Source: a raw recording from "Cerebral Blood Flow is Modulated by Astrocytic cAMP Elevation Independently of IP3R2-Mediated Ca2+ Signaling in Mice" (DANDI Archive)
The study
Astrocytes wrap the brain's blood vessels. The authors ask whether raising astrocyte cAMP changes vessel diameter, and whether this needs calcium release through IP3R2. bPAC, a bacterial enzyme that makes cAMP under blue light, was expressed in mouse cortical astrocytes by AAV.

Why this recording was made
It is one of many; the collection compares bPAC mice with controls and IP3R2 knockouts. Here, a 12-week female bPAC mouse under ketamine-xylazine; the file's strain field lists an Itpr2 mutant line, but the caption does not state the genotype, so knockout status is unsure. Somatosensory cortex is seen from above by one-photon macroscope. Albumin-mScarlet labels plasma, so surface vessels are bright. Left: fluorescence. Right: smoothed change from the first 18 s (grey none, white +5%, black -5%); bright lines along both walls mean widening, dark lines narrowing, one of each movement. Blue light: 18.9-19.9 s; its leak into the camera can dim all vessels. Clip 0-119.2 s, 150 frames, about 0.8 s apart, each averaging 4 raw frames; sideways shifts corrected, broad brightness changes divided out. Bleaching background can slowly brighten all vessels. Scale not recorded; it may be uneventful.

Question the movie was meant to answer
Does the width of surface vessels change after the blue-light pulse, and if so which vessels, when and in which direction?

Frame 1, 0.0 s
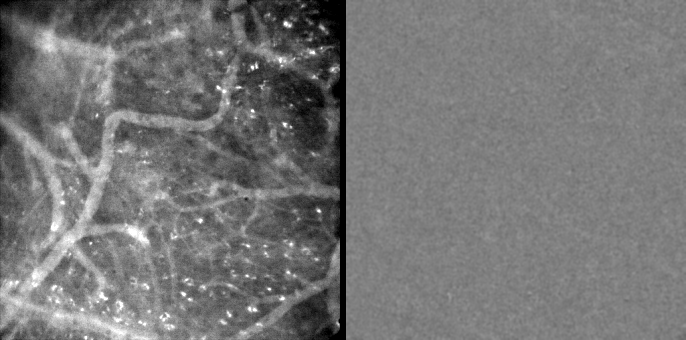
The pial arteries on the surface of somatosensory cortex are already wide before any blue light, so the smooth muscle in their walls is probably relaxed. Albumin-mScarlet fills the plasma of a branched network. Plasma label alone does not separate arteries from veins, but calibre does here: the sharply bent trunk and its side branches are about 20-40% wider than in another recording of this field from the same mouse, while the vessel curving beside the trunk and those on its far side match within about 10%. Only a strongly contractile wall should vary that much, so the bent trunk is probably an artery and the steadier vessels veins. The scattered bright specks between vessels are probably macrophages that have taken up labelled albumin, but this is a guess.

Arterial width is set by smooth muscle tone, which falls or rises with signals from endothelium, neurons and astrocytes. Astrocytes, unlabelled here, form the glia limitans beneath the pial vessels and wrap penetrating vessels with endfeet. The pulse at 18.9 s should drive bPAC to make cAMP inside them, testing whether this alone changes vessel width. An artery that starts wide has less room to widen further.

For now the walls are holding still: the change map is evenly grey with fine noise. Ketamine-xylazine also influences this resting tone; in spontaneously breathing mice it raises blood CO2, which widens arteries and weakens evoked dilation (PMC7317444).

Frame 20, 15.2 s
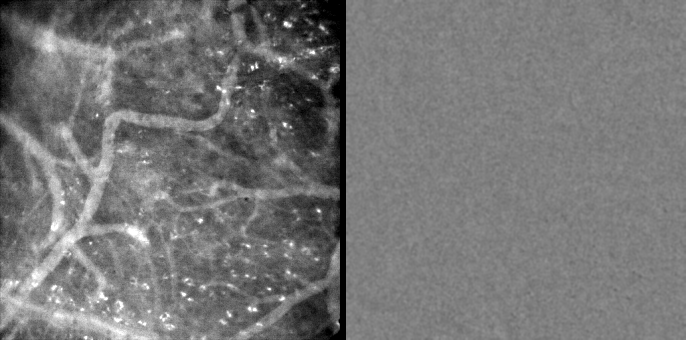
The pial arteries keep their starting calibre through these 15 s, still before the blue light, so smooth muscle tone appears steady. The width of the bent trunk and its branches, averaged together, varies by only about 0.3%, no more than that of the veins, and no vessel develops lasting paired lines. The faint streaks along the large vessel at the lower edge come and go without matching on both walls, so they look more like slight tissue movement than a change in width.

In other anaesthetised mice, cortical arterioles show vasomotion, a slow rhythm driven by smooth muscle calcium that changes their radius by about 3% (PMC10942987). In another recording of this mouse the same arteries, narrower then, wander by about 1% before the light, so a rhythm of that size would have been resolved. Its absence here fits arteries that are already relaxed, with little tone left to oscillate, though deeper anaesthesia could also explain it. These frames belong to the reference period, which hides a steady offset but not an oscillation. A sustained paired change after the pulse would therefore stand out against this quiet baseline.

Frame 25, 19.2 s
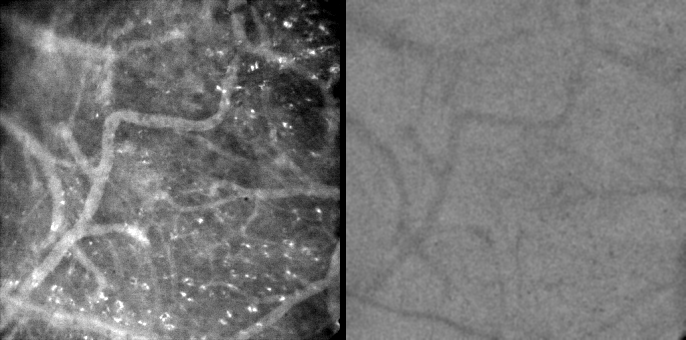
Blue light is now reaching the cortex, so bPAC in the astrocytes should be starting to convert ATP into cAMP, although nothing here reports cAMP directly. The pial vessels have not visibly changed calibre. They held steady through 18.4 s, and at 19.2 s arteries and veins of every size darken together, across the full lumen rather than along paired walls. That is what blue light leaking into the camera would produce, so this frame is not evidence of constriction.

The timing fits too. The pulse began about 0.3 s ago, and cAMP must build up, then act on the wall through some astrocyte signal before smooth muscle can shorten or relax, steps that probably take seconds. A true response should outlast the light, appear as lines along both walls, and favour arteries, whose muscle is thicker than that of veins.

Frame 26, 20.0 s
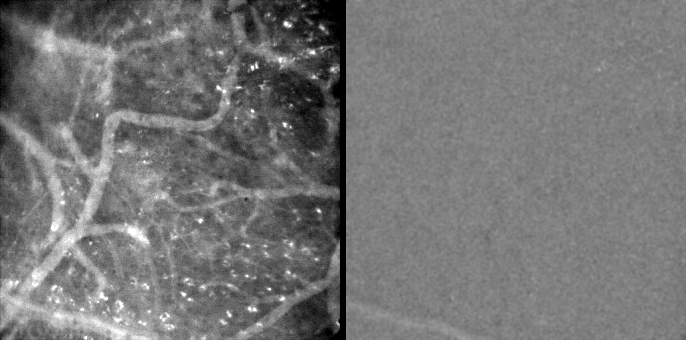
The pial vessels are still at resting calibre just after the blue light ends, so smooth muscle tone has not visibly shifted within about a second of bPAC activation. The dimming that covered arteries and veins alike at 19.2 s is gone by 20.0 s, and the sharply bent trunk, its branches and the finer vessels leave no paired lines in the change map. Recovery that fast, in step with the light, supports the reading of camera leak; a real constriction would be unlikely to reverse so completely in under a second.

One faint bright band runs along the large vessel at the lower edge, where streaks came and went before the pulse. It lacks a clear partner on the other wall, so slight movement remains more likely than dilation.

The astrocyte signal need not have stopped: in other work, bPAC stays active for some seconds in the dark, and cAMP lasts until phosphodiesterases degrade it. Any vascular response would therefore probably come later.

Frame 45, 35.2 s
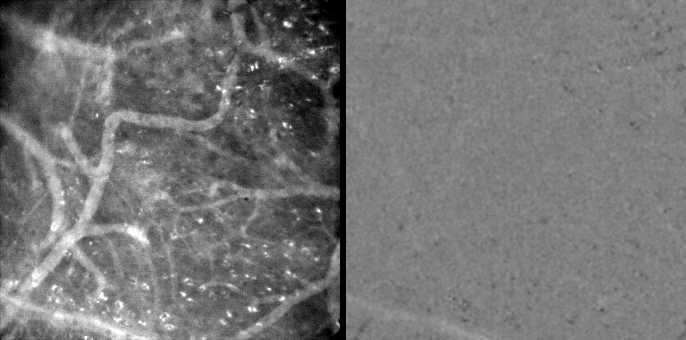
The pial arteries still show no change in calibre 15 s after the pulse, so any cAMP made in the astrocytes has not yet moved smooth muscle tone enough to resolve here. The bent trunk and its branches stay within about 0.4% of their starting width. Very faint bright traces near the side branches at the lower junction by 35.2 s barely exceed the noise and need to persist before they could count as dilation. The band along the large lower vessel keeps fading and returning, as it did before the light.

What becomes visible, from about 27 s, is a scatter of small dark spots where the bright specks are dense. Their loss is smooth and shows no lasting step at the pulse, so label held in stationary cells is probably bleaching steadily, whereas flow renews albumin in the plasma; slight drift of the specks could contribute. This fits the macrophage guess without proving it, and it is not constriction.

In another recording of this mouse the same arteries, which started narrower, had widened by several percent by this time after the pulse. Failed bPAC expression or loss of IP3R2 is therefore not the simplest reason for the quiet vessels, provided that widening was driven by the light. Arteries already near their widest may have little left to give.

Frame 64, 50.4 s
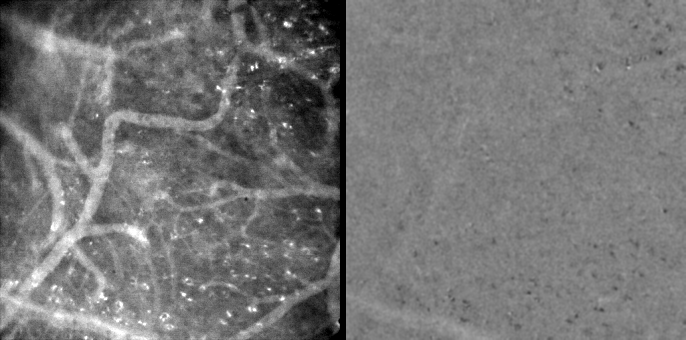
The pial arteries may be starting a very slight relaxation: from about 43 s the bent trunk and its right-hand and upper side branches widen together, by about 0.7% at 50.4 s, 30 s after the pulse. No single frame shows this as paired lines; it appears only when many frames and the whole length of the vessels are averaged. Individual veins drift by up to 2% in either direction, and the tissue shifts by a few hundredths of a vessel width over the same period, so the change is at the limit of what can be resolved. The visible sign is a weak bright trace along one side of the trunk's lower, straight stretch from about 45.6 s, without a clear partner on the opposite wall. The large lower vessel's band still fluctuates but is becoming stronger.

The dark spots among the specks keep growing in number and contrast, as expected if stationary label bleaches. Some near the upper branch instead pair dark with bright, which points to slight drift.

In neurons, cAMP from a brief flash of a related light-driven cyclase falls within seconds, but the kinase activity it starts lasts about 10 minutes (PMC8522238). A slow vascular response therefore remains possible, but a fast, strong one is now unlikely in this recording.

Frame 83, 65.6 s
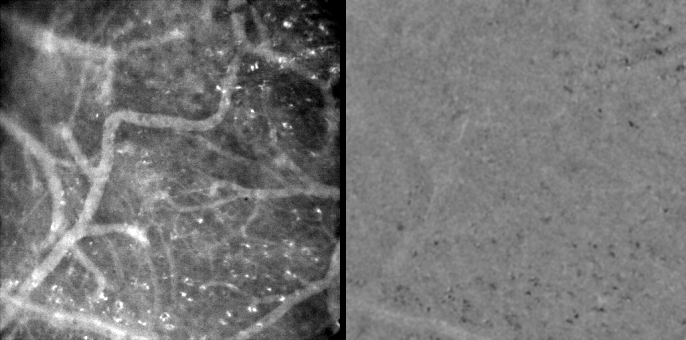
The bent artery may be relaxing very slightly, 46 s after the pulse: most of the trunk and its branches now hold about 1% above their starting width, while the veins, averaged together, have not changed. That shared, artery-specific course is what slight smooth muscle relaxation would give, but it is no larger than the drift of some single veins, so it is not established. In the map it shows only as weak brightening along the trunk's lower stretch, with thin traces on the inner wall just below the bend and, farther down, apparently on the opposite wall. Neither has an obvious dark partner, which makes a simple sideways tissue shift less convincing.

Much of the brightening fills the lumen, and this need not mean dilation: flow renews plasma albumin while stationary label bleaches, so vessels gain relative brightness. Veins do the same, and so do vessels in a control mouse. The large lower vessel's broad, fluctuating band may partly reflect this, and the dark spots among the specks persist. Any link between the artery's slight widening and astrocyte cAMP is unproven.

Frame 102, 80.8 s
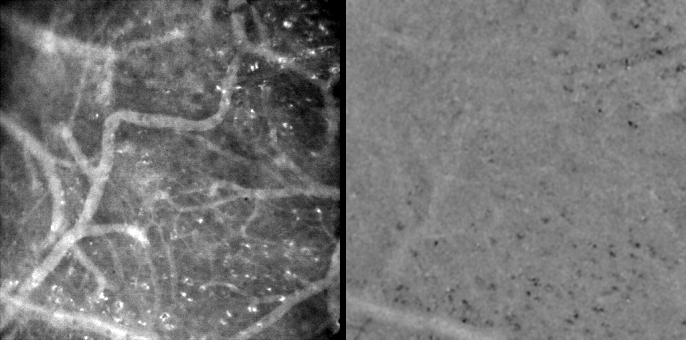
The bent artery stays about 1% wider than at the start, about 61 s after the pulse, so the slight relaxation suggested earlier has levelled off rather than grown. Most of the trunk and its branches share it, and pooled veins stay level. Single frames still lack paired wall lines; averaged over this interval, the wall on the inner side of the bend gains most, and the opposite wall moves little but does not retreat, which favours slight widening over a sideways shift. The amount remains within the drift seen in some single veins, so it is not secure.

The side branch curving from the lower junction gains a faint single line by 78.4-80.8 s, but similar traces faded there before. The large lower vessel's broad band weakens near 76.8 s and is at its strongest of the interval at 80.8 s.

The low, lumen-wide brightening of several vessels, arteries and veins alike, fits renewed plasma albumin outlasting stationary label, whose dark spots persist. The lower band's fluctuation probably needs something more, such as small tissue or focus shifts. Nothing ties either change to astrocyte cAMP.

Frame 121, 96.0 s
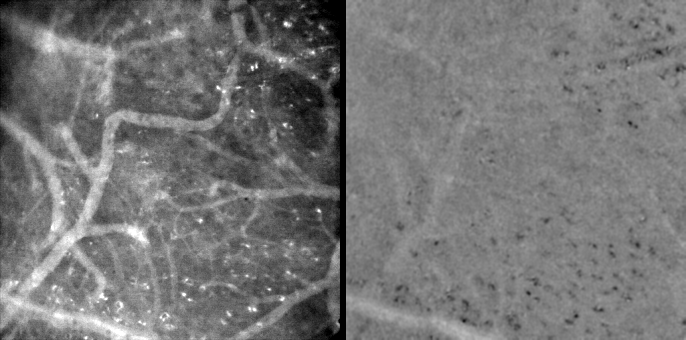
The bent artery still holds about 1% above its starting width, about 76 s after the pulse, without a visible dilation along its walls. Its weak brightening now lasts through most of the interval and by 96.0 s extends from below the bend past the lower junction. It mostly fills the lumen, and the neighbouring curved vein brightens the same way without widening consistently, so this slow gain fits flowing plasma albumin being renewed while stationary label bleaches. The slight extra width is a separate, less certain change that could be weak smooth muscle relaxation. The large lower vessel keeps its stronger band, peaking near 88.0 s. The side branch's faint line at 80.8 s fades, then returns weakly by 93.6 s, so it remains unconvincing.

A fine vessel on the side away from the trunk now begins to carry more plasma signal. Its oblique course, crossing a larger vein, can be followed as one thin bright line at 88.8 s and then weakens. It could hold fewer red cells, be slightly wider or have shifted in focus.

Rows of dark spots deepen near the upper branch, but they cross its course rather than follow its walls, so they suggest bleaching and drift, not constriction.

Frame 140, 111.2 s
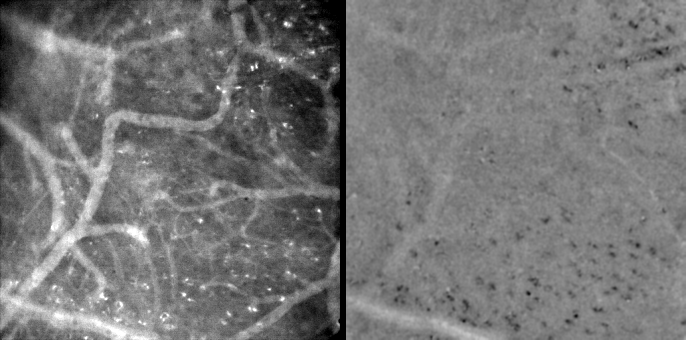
The bent artery is returning toward its starting width about 91 s after the pulse: the slight extra width holds at about 0.9% until near 100 s, then falls to about 0.2% by 111.2 s. Its lumen brightness does not fall with it but stays at its highest, so brightness and width have separated. This supports reading the brightening as renewed plasma albumin against bleaching stationary label, and the width as a small, temporary change, either weak smooth muscle relaxation or slow tissue drift. The large lower vessel's band grows to its strongest at 104.8 s, then weakens and recovers in part.

The fine vessel on the side away from the trunk keeps gaining plasma signal. Different stretches stand out at different moments, near the edge at 98.4 s, at the hook at 108.8 s and along the oblique part at 111.2 s, but they lie on one thin course that was already brighter before, so this is a single vessel changing gradually rather than several brief events. Fewer red cells would leave more labelled plasma in its lumen, and slight widening or a focus shift could do the same. Fine vessels also brighten and darken in a control mouse, so this need not reflect astrocyte cAMP.

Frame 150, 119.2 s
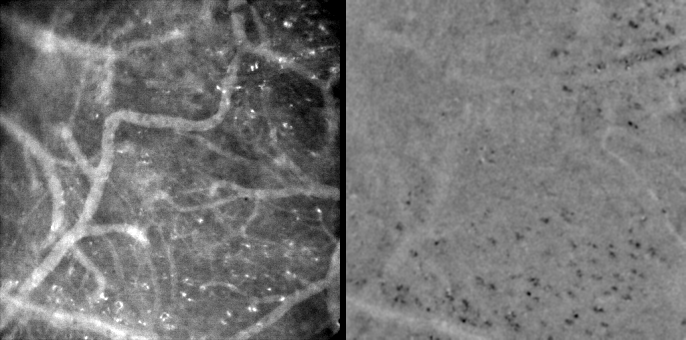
The pial arteries end the recording at about their starting calibre, about 99 s after the pulse, so the slight extra width of the bent trunk and its branches has gone. At the last frames arteries and veins read equally narrow, within about 1% of the start. The trunk and the curved vein keep their weak, diffuse brightening without paired wall lines. The large lower vessel's band weakens by 117.6-119.2 s but stays well above its level at the time of the pulse, so a slow gain and a faster fluctuation are both present.

The hook and the oblique stretch of the fine vessel now form one continuous, thin, curving course at its brightest so far. It could be widening slightly, but fewer red cells or a focus shift would also admit more plasma signal, and nothing ties it to the pulse.

Any arterial response here was therefore at most about 1%. In another recording of this mouse the same arteries, starting narrower, widened by about 8% after the pulse with clear lines on both walls, so they can dilate and the method can show it. Arteries already relaxed before the light are a likelier explanation than weak bPAC expression or IP3R2 loss, though the order of the recordings is unknown, and genotype and controls are still needed to judge the cAMP pathway.

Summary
Smooth muscle in pial artery walls sets how much blood enters the cortex, and astrocytes beneath these vessels and around their penetrating branches can influence that tone. Here blue light should make bPAC raise astrocyte cAMP, while labelled albumin shows the plasma-filled lumen. The bent trunk and its branches are probably arteries, and they start about 20-40% wider than in another recording of the same mouse, while veins match within about 10%. From 0 to 18.4 s the vessels held steady, without visible vasomotion. At 19.2 s all vessels dimmed together and recovered by 20.0 s, as expected from light leak rather than constriction. Stationary bright specks lost signal steadily, visibly from about 27 s, probably by bleaching. From about 43 s the arteries widened by about 1%, held this until about 100 s and were back at the start by about 115 s; this is at the limit of resolution. Their lumen brightened slowly to the end, as veins did. The large lower vessel brightened with fluctuations, most at 104.8 s. A fine vessel brightened gradually from about 80 s and was continuous by 119.2 s.

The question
The movie answers partly: no surface vessel clearly widens or narrows after the pulse. The frames at 20.0, 50.4, 96.0 and 119.2 s lack sustained, paired wall lines. Averaged over many frames, the arteries show a possible widening of about 1% from about 43 to 100 s, but single veins drift by up to 2% and nothing ties it to cAMP. The trunk's brightening fills the lumen and outlasts this widening, so it fits renewed plasma albumin against bleaching tissue label. In another recording of this mouse the same arteries, starting narrower, widened by about 8% after the pulse with bright lines on both walls. The weak response here is therefore probably due to arteries that were already relaxed; the order of recordings, the genotype and light-free trials would be needed to confirm this.

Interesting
1. The arteries start wide and hardly respond, whereas in another recording of this mouse they start narrow and dilate. Prior relaxation may leave little room to dilate, as in mice with raised blood CO2 (PMC7317444). I am confident of the width difference, not of its cause. Repeating the pulse at several starting widths, with blood gases measured, would test this.

2. A fine, curving vessel brightens gradually from about 80 s. It could be receiving fewer red cells or widening slightly; confidence is low, since focus could contribute and fine vessels also change in a control mouse. Two-photon line scans of diameter and red cell flux, with and without light, would test this.

3. The large lower vessel gains brightness slowly and fluctuates on top of that. Its plasma fraction could be changing, or its depth could be shifting slightly. I am confident of the change, not its cause. Labelled red cells, depth-resolved imaging and a respiration record could separate these.

